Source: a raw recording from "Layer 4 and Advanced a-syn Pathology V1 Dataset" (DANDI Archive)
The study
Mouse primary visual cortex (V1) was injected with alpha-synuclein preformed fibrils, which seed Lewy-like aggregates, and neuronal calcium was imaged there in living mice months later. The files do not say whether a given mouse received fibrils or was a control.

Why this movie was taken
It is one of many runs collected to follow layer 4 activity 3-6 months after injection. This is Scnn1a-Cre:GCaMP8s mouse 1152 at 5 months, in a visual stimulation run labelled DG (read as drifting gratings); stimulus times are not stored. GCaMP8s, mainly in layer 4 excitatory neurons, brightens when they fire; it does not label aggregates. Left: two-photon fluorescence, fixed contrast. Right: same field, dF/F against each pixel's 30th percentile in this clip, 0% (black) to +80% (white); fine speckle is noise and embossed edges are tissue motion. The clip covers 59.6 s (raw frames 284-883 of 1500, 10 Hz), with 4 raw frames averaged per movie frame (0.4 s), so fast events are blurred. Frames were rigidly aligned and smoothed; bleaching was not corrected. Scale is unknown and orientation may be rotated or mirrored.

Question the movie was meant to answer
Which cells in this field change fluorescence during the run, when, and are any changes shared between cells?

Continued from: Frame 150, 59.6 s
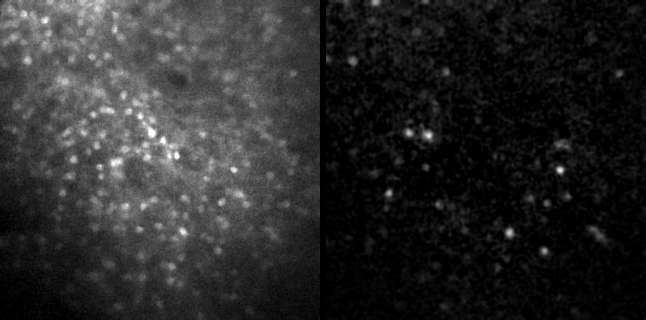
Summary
Layer 4 excitatory neurons receive thalamic input and amplify it through recurrent excitation held in check by inhibition. Calcium entering during spikes brightens GCaMP8s, so somatic rises report firing, while the neuropil signal partly reports axonal and dendritic activity. For most of the minute only a small, changing subset was active, on average about 6% of 120 somata that responded at some point. Brief events came first (0-1.6 s), then sustained ones: a separated pair from 3.2 s, and a neuron below the cluster from 9.6 s to about 15.2 s. Two more neurons shared a plateau at 23.6-24.4 s, then diverged. A population event came at 37.2-38.8 s, when four dispersed cells reached the display ceiling and roughly 20 of the 120 were active; the group separated from 40.0 s. A looser burst followed at 42.8-44.0 s, overlapping activity in rim cells at 46.8-51.6 s, a pair at 54.0 s, and further shared onsets at 55.2-58.4 s, when a similar number were active. At 59.6 s a few cells held their level while the neuropil fell. Multi-second plateaus probably reflect continued firing, and later declines probably adaptation or lost input.

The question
The movie answers this largely. Individual somata change at different times: compare the sets at 0.0, 13.2, 37.2, 45.2 and 59.6 s. Long bouts in single compact somata, such as the neuron below the cluster, are especially secure. Some changes are shared: the onsets at 37.2-38.0, 42.8, 55.2 and 57.2-58.0 s involve more cells than time-shuffled traces give, but durations differ. The number of active somata also rises and falls with the neuropil (correlation about 0.7). The abrupt neuropil drops at 45.2 and 49.2 s exceed the contrast loss of resting somata, so waning shared input is likelier than illumination or focus alone. Movement does affect 0-4.8, 37-43 and 53-58 s, where faint somata are less secure. Neuropil swings of similar size occur in a spontaneous run from this mouse, so they need not be visual responses. In other work, V1 neuropil fluctuates coherently over at least 200 micrometres without depending on the stimulus (PMC5519560). Without stimulus times, visual responses and arousal cannot be separated, and treatment effects cannot be judged.

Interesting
1. The same neurons are reused. The separate cell beyond the cluster fires at about 20-32, 35-45 and 53-59 s, the neuron below the cluster at 9-16, 22-24, 26-36 and 51-54 s, and the far-side cell at 3-12 s and again near 55 and 58-59.6 s. Ten cells carry about two fifths of the summed activity. This could be repeated tuned responses or a few excitable cells. Recurrence is sure, its cause unknown. Test: extract traces from the whole run and align them to stimulus times.

2. One of the brightest somata, in the chain along the cluster's upper side, stays bright throughout but hardly changes in dF/F. It could have high indicator expression, stressed calcium handling or tonic firing hidden by the baseline. The mismatch is fairly sure, the cause open. Test: follow it across sessions, check for nuclear filling, and stain for phosphorylated alpha-synuclein afterward.

3. Activity often seems to pass between neighbours, but this is not clearly local. Bouts ending as another cell's begins are more frequent than in time-shuffled traces for nearby pairs and also for distant ones, and correlation between cells does not fall with distance. Shared timing across the population explains this better than neighbour-to-neighbour exchange. I have moderate confidence. Test: repeat over the full run, using measured tuning.

